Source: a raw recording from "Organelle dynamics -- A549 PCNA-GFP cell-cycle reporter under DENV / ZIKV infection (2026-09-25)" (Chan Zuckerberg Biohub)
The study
Live A549 human lung adenocarcinoma cells, endogenously tagged with PCNA-GFP, were seeded at 70,000 per well and left uninfected (well C2) or infected with Dengue (C3) or Zika virus (C4) at MOI 5. They were imaged in 3D on the mantis label-free and light-sheet microscope, 33 fields per condition.

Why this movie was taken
It is one uninfected control field from well C2, in a collection made to compare organelle and cell-cycle dynamics with and without infection; it was not chosen for what it shows. Left: PCNA-GFP fluorescence (white), a reporter of DNA replication foci in S phase. Right: label-free phase of the same field, one plane. There are 91 frames, 30 min apart, from 3 h to 48 h after the other wells were infected; 0.227 µm per pixel. The fluorescence is a projection that may not span the cells' whole depth, reduced in size and shown at gamma 0.55 with fixed contrast, so bright parts can saturate. Bleaching, drift and focus are uncorrected. Fields of one well can overlap, so they are not independent replicates. Virtual-stain channels are not shown.

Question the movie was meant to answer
How do the PCNA signal, cell cycle and cell behaviour change over time without infection, as a baseline for the infected wells?

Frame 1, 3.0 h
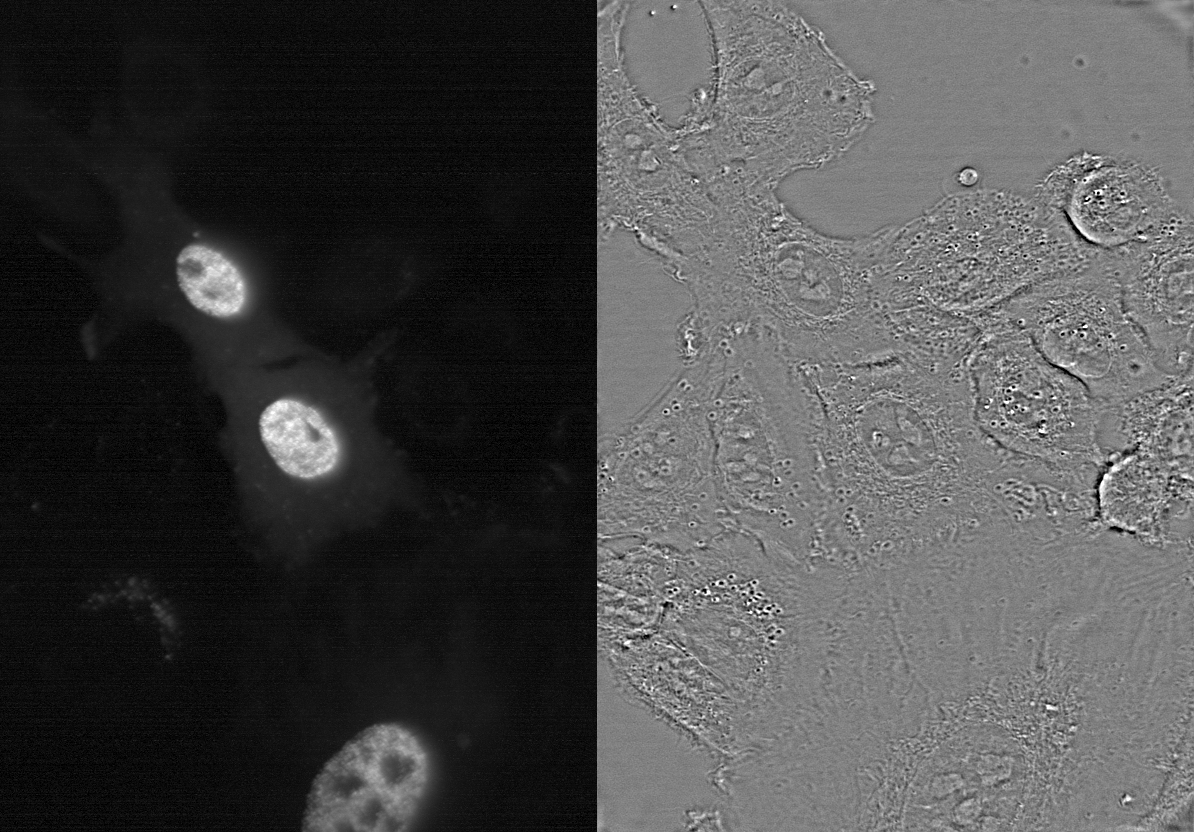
A549 cells are a lung carcinoma line of alveolar type II origin that spread, crawl and divide as a patchy sheet, here without virus. PCNA is the sliding clamp that tethers DNA polymerases to their template. In G1 and G2 it is mostly diffuse in the nucleus; in S phase it gathers at replication sites, usually as many fine foci early, around nucleoli and the nuclear edge in mid S, and as fewer, larger foci late. The movie can therefore follow replication and division in unstressed cells as the baseline for infection.

At 3 h the cells form a loose sheet with open gaps, and phase contrast shows intact nuclei with clear nucleoli in many of them. Only three nuclei carry strong PCNA-GFP, so the population is probably mosaic for the tag, although low PCNA in non-cycling cells could contribute. The two neighbouring nuclei have a dense, fine mottle and exclude PCNA from nucleoli, compatible with early S, but a single frame cannot rule out G1 or G2. The third belongs to a very large, flat cell, possibly polyploid, with several nucleoli. Faint puncta in a granule-rich unlabelled cell are probably autofluorescent vesicles rather than replication foci. A few thick, rounded cells could be mitotic or just poorly spread.

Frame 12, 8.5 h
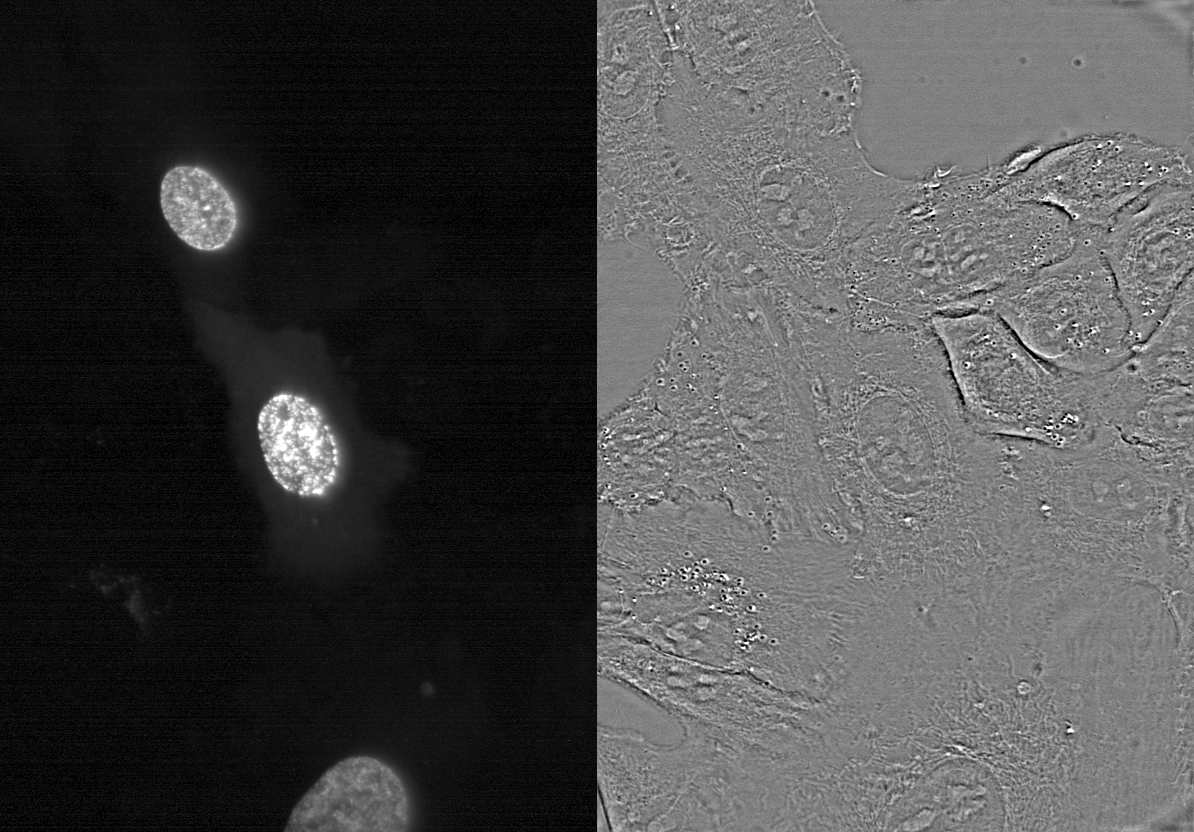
The two neighbouring labelled cells are moving through S phase, which confirms the early-S reading at 3 h. In the lower one, PCNA fills in the nucleolar gaps by 5 h, lines the nuclear edge and forms distinct foci by about 6 h, then gathers into large, intense clusters by 8.5 h. This is the mid-to-late S shift, as forks move from open chromatin to heterochromatin around nucleoli and the lamina. Its neighbour follows roughly 2 h behind, now showing a rim and scattered puncta. Both nuclei enlarge by about a third, as expected while DNA accumulates. The giant nucleus also loses its nucleolar gaps and dims, perhaps through S progression, though focus or bleaching could contribute.

Two unlabelled cells probably divide. One beside the upper gap is round on retraction fibres at 3.5 h, with a central bar resembling a metaphase plate and a dim diffuse signal (weak tag or autofluorescence), and flat material replaces it by 4 h. Another beside the left-hand gap rounds at 7.5 h and flattens within an hour; neither shows separating chromosomes. The sheet closes its oval hole by 5 h, and most of the thick cells flatten, suggesting several were poorly spread rather than mitotic.

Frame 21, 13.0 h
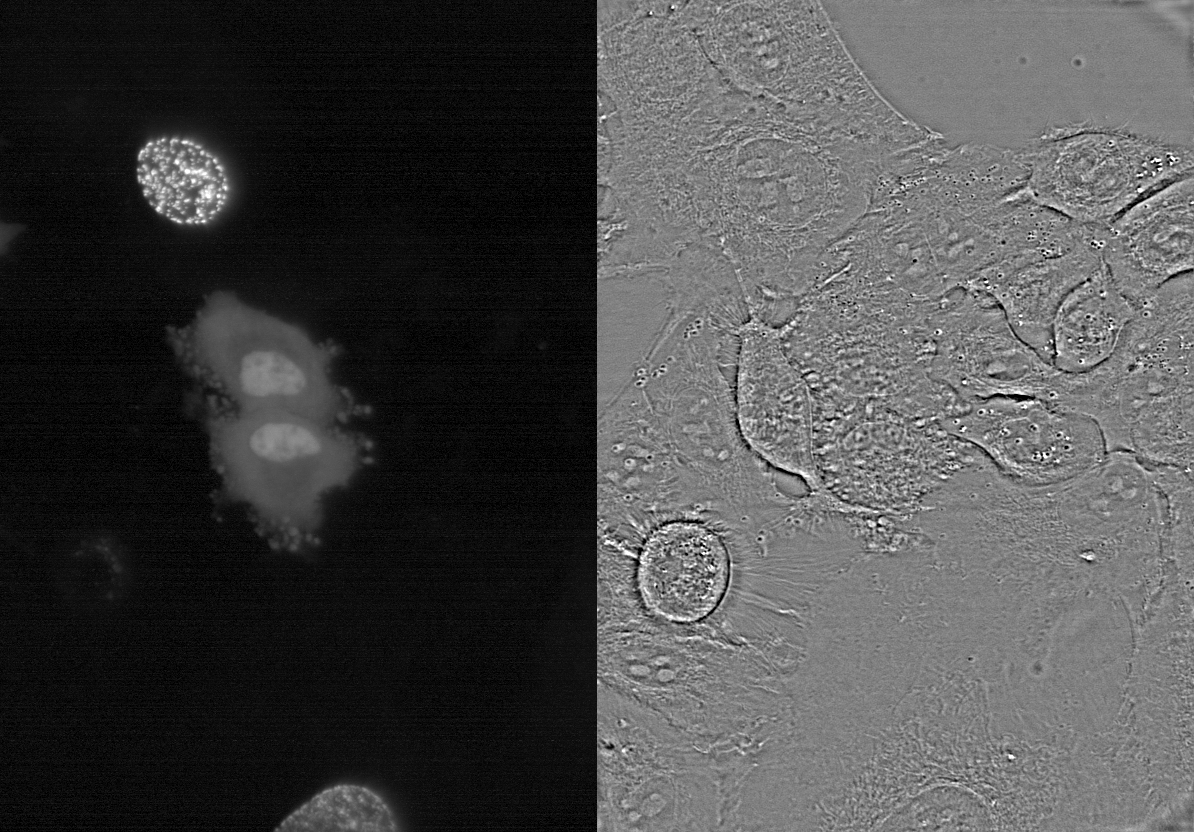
The lower labelled cell completes S phase, passes through a short G2 and divides. Its large late-S foci persist at 9 h, but by 10 h PCNA is smooth and excluded from nucleoli, as expected once clamps are unloaded from finished DNA. This G2 state lasts about 2 h. By 12 h the cell has rounded, tethered by retraction fibres. Nuclear envelope breakdown has released PCNA throughout it, and a faint dark bar is probably the metaphase plate excluding the protein. By 13 h two daughters are respreading with ragged, blebbed edges and re-importing PCNA into their new nuclei, although much remains cytoplasmic.

The upper neighbour only now reaches sharp, late-S-like foci, so its lag has widened from about 2 h in early-to-mid S to about 4 h. The giant nucleus develops puncta and a rim, supporting S phase.

Unlabelled cells are cycling too: one rounds at 9 h and is replaced by a flatter pair, another appears as a rounded doublet at 11 h, and the granule-rich cell is round at 13 h, probably entering mitosis.

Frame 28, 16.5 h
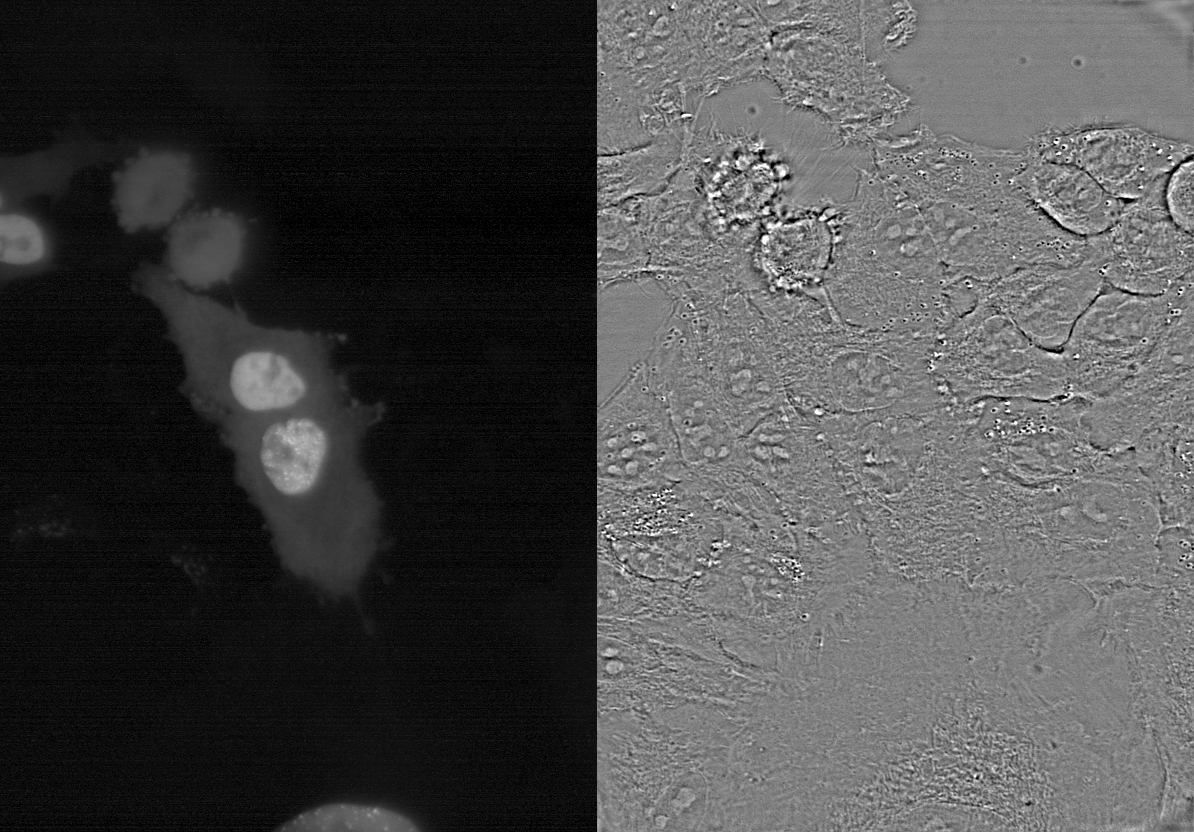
The upper labelled cell finishes S phase and divides about 4 h after its neighbour, in keeping with the wider lag. Its large late-S foci last until 13.5 h, then dwindle to a few by 14 h as the last clamps are unloaded. PCNA stays smooth through a roughly 1.5 h G2. At 16 h nuclear envelope breakdown has spread it through a retracting cell, and by 16.5 h two rounded, blebbing daughters sit beside a newly opened gap, with no PCNA-filled nuclei yet.

The first daughters' nuclei enlarge and re-import PCNA, and one gains fine puncta at 16.5 h, perhaps starting S phase after a G1 of only about 4 h. Their nuclei now lie close, with no visible boundary between them, so overlap or failed cytokinesis is possible. Another labelled cell spreads in at the left edge, its nucleus small and smooth by 15 h, so probably in G1.

The giant nucleus forms coarse foci by 16 h and has mostly lost them at 16.5 h, suggesting S phase is ending, though focus could contribute.

The granule-rich cell probably divided: two separate granule clusters replace it. Another unlabelled cell shows a metaphase plate at 13.5 h and is a rounded doublet by 14 h; a further doublet forms at 15 h.

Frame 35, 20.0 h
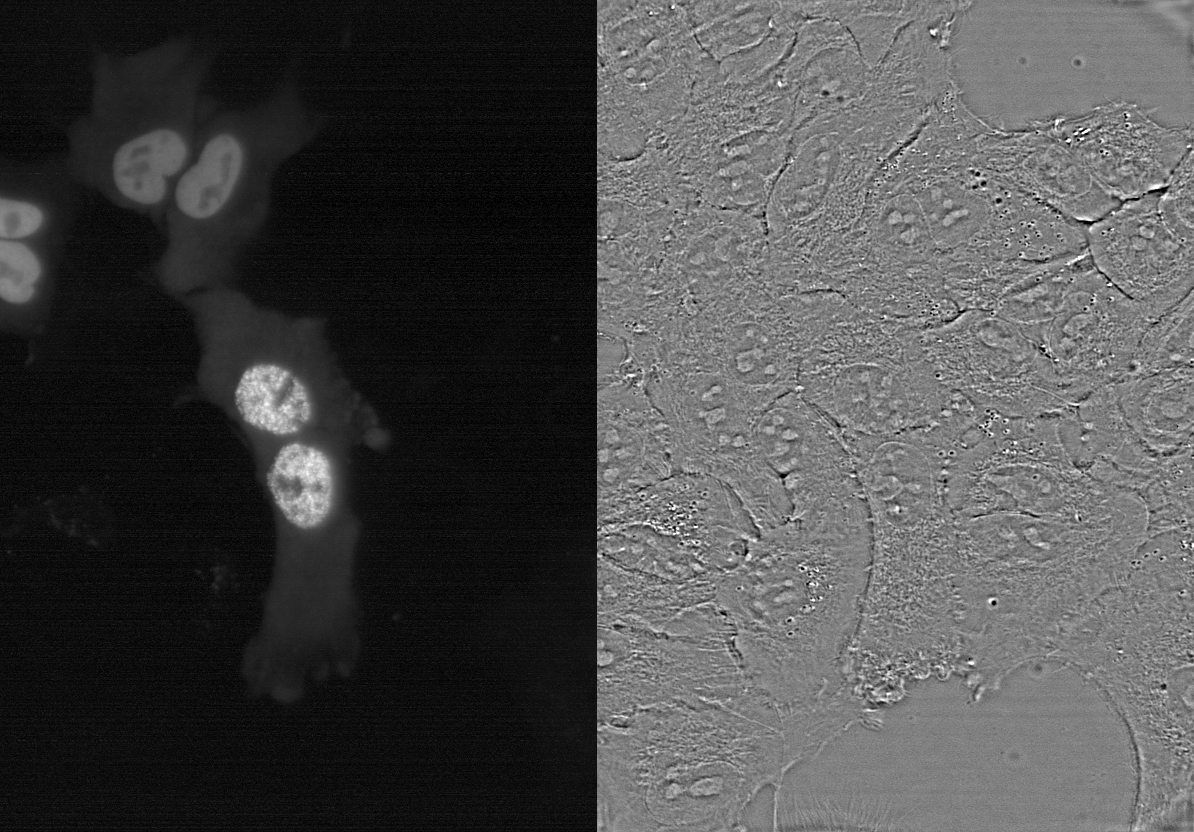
The first daughters are now replicating their DNA, having entered S phase 4 to 5 h after mitosis. One nucleus already had puncta at 16.5 h and its sister follows by 17.5 h; both then brighten as dense, fine foci fill the nucleoplasm but spare the nucleoli. That is early S, as clamps load at many euchromatic origins, and it confirms a short G1. Their near-synchrony fits shared timing inherited from the mother or a shared cytoplasm, since no boundary separates them.

The later daughters re-form nuclei and import PCNA by 17 h, respread over the gap and enlarge. Their PCNA stays smooth with clear nucleolar gaps, as expected in G1. A second smooth nucleus joins the first labelled one at the left edge by 19 h.

The giant cell enters mitosis. Its nucleus is smooth at 18 h, but at 19 h PCNA is diffuse through a retracting body trailing fibres, consistent with envelope breakdown. It then withdraws out of view, leaving a gap into which the first daughters' cytoplasm extends a ruffled edge; an overlapping field of the same well shows the giant cell fully round at 19.5 to 20 h.

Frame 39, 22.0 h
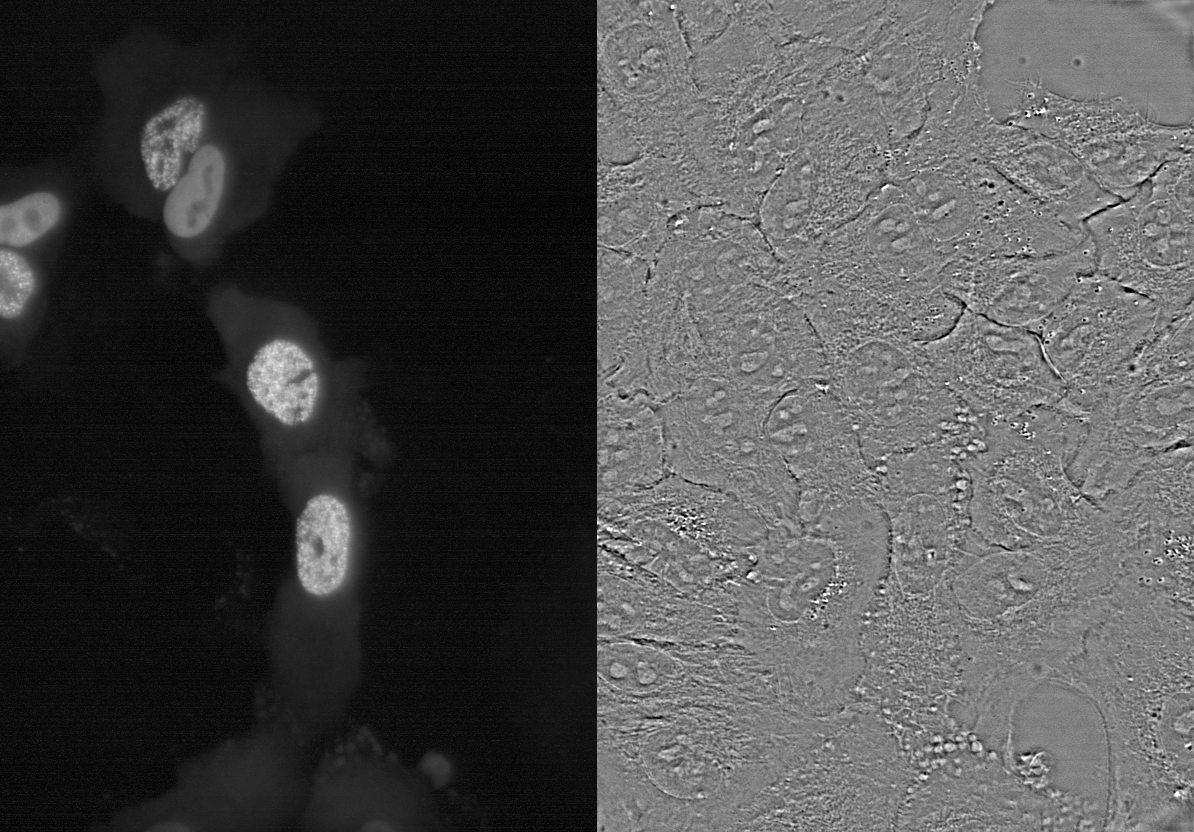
The two later daughters have fallen out of step in G1. One gains faint PCNA puncta at 20.5 h that are sharp by 21 h, so it probably starts S phase about 4 h after division. Its sister still has smooth PCNA and clear nucleolar gaps at 22 h, so sisters can commit to replication at least 1.5 h apart. A pair at the field's left edge does the same: the lower nucleus gains puncta from about 21.5 h while the upper stays smooth. The lower one had been smooth since 15 h, so its G1 lasted at least 6.5 h.

The first daughters remain in early S, with dense fine foci and no coarse clusters yet. Their nuclei move well apart, and a faint boundary seems to appear between them, which weakens my suggestion of failed cytokinesis.

From 21 h, two broad labelled cells with blebbing margins spread back in from below and largely fill the lower gap; nuclei just appear at the edge by 22 h. They are the giant cell's progeny. Its division lies outside this field, but an overlapping field of the same well shows it splitting three ways between 20.5 and 21 h, as expected of a polyploid cell with a multipolar spindle.

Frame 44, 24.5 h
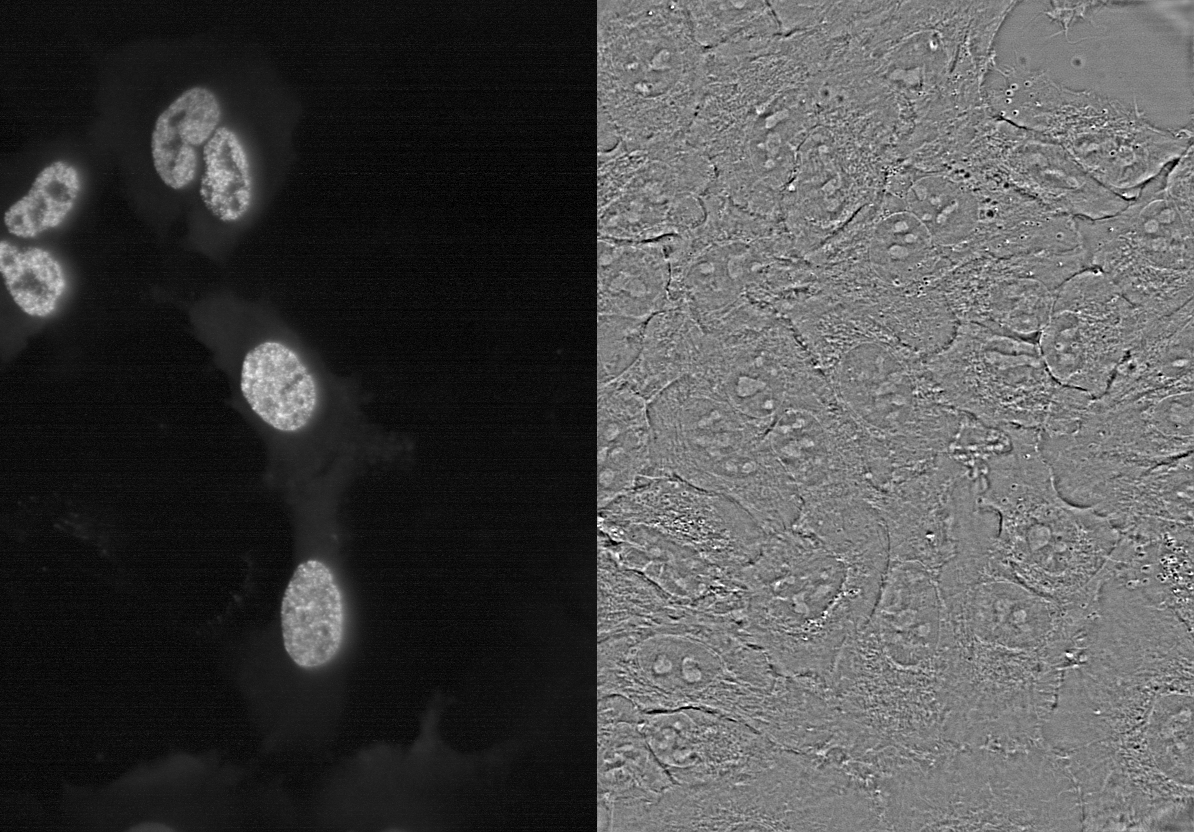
The lagging sisters now commit to S phase, so all six nuclei lying well within view are replicating. The later daughter that still had smooth PCNA at 23 h is filled with sharp foci at 23.5 h, roughly 7 h after division and 2.5 h behind its sister. A switch this complete within one frame interval fits clamps loading at many origins almost at once, after a G1 of variable length. In the left-edge pair the second nucleus follows by 22.5 h, only about 1 h late.

The first daughters advance toward mid S, about 7 h after entering: PCNA fills in the lower nucleus's nucleolar gaps by 24 h and nearly all of the upper one's, and both nuclei enlarge, repeating their mother's sequence at 5 h. Their cytoplasm narrows between them as the nuclei separate, further weakening failed cytokinesis.

The blebbing margins of the giant cell's probable progeny smooth into thin protrusions, and cells close the lower gap by 24 h, consistent with completed respreading.

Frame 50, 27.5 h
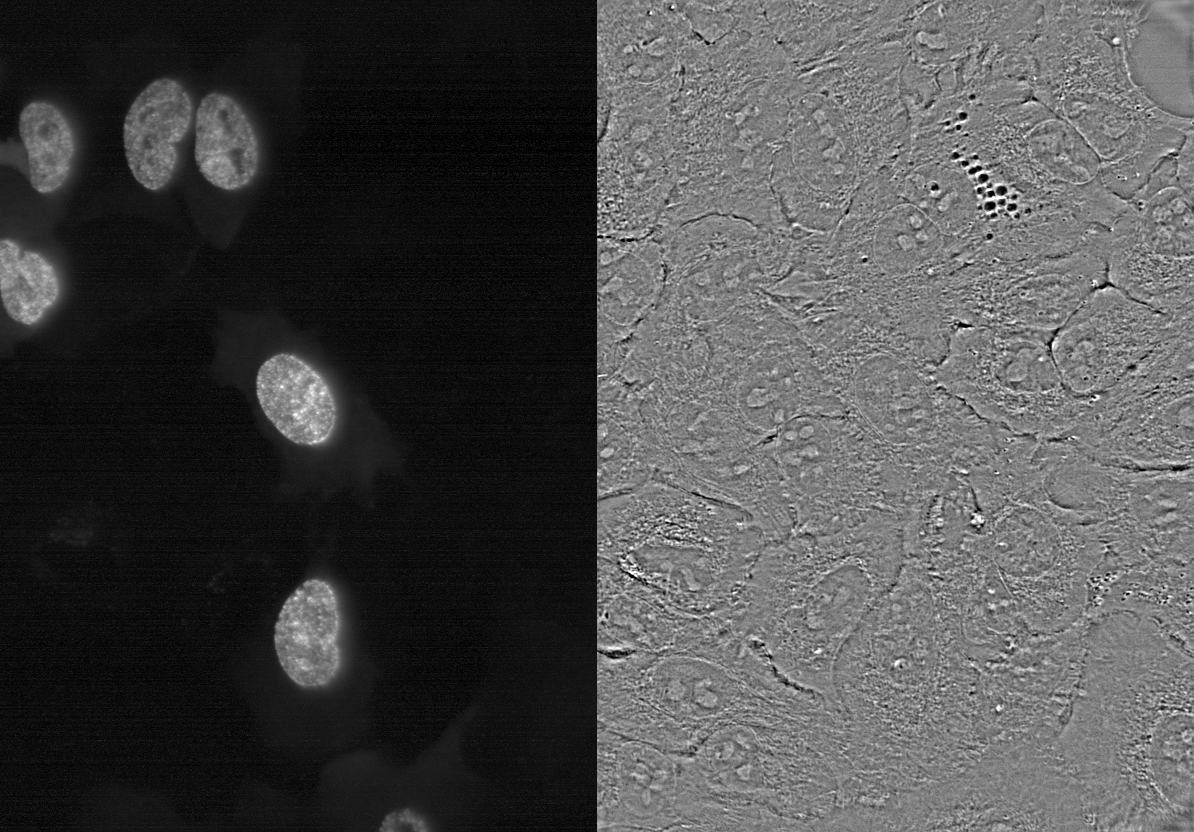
The first daughters progress from early-to-mid S into mid S, about 10 to 11 h after entering it. PCNA brightens into larger patches and a dotted rim in the upper nucleus by 27 to 27.5 h, while the lower shows patches and edge foci more weakly. This suggests clamps are shifting toward perinucleolar and lamina-associated chromatin, though neither nucleus yet has their mother's few, large late-S clusters. The labelled cytoplasm linking them thins away, so completed cytokinesis now looks likely.

One nucleus of the giant cell's progeny, at the lower edge, starts S phase: its PCNA is smooth at 26 h and gathered into sharp foci at 26.5 h, about 6 h after the giant cell divided. A small PCNA-containing body beside it is probably a micronucleus.

The later daughters' nuclei enlarge and separate while keeping finer puncta and nucleolar gaps, as expected earlier in S. The left-edge pair's upper nucleus dims, smooths and enlarges, as the first daughters' nuclei did on leaving early S, so an exit after only about 5 h is unlikely.

Among unlabelled cells, one accumulates enlarging vesicles. They contrast oppositely to dense nucleoli, suggesting fluid-filled vacuoles, perhaps macropinosomes, rather than lipid droplets. Another contracts on retraction fibres at 26 h and flattens again within an hour, without resolved division. Neighbours spread across most of the upper gap.

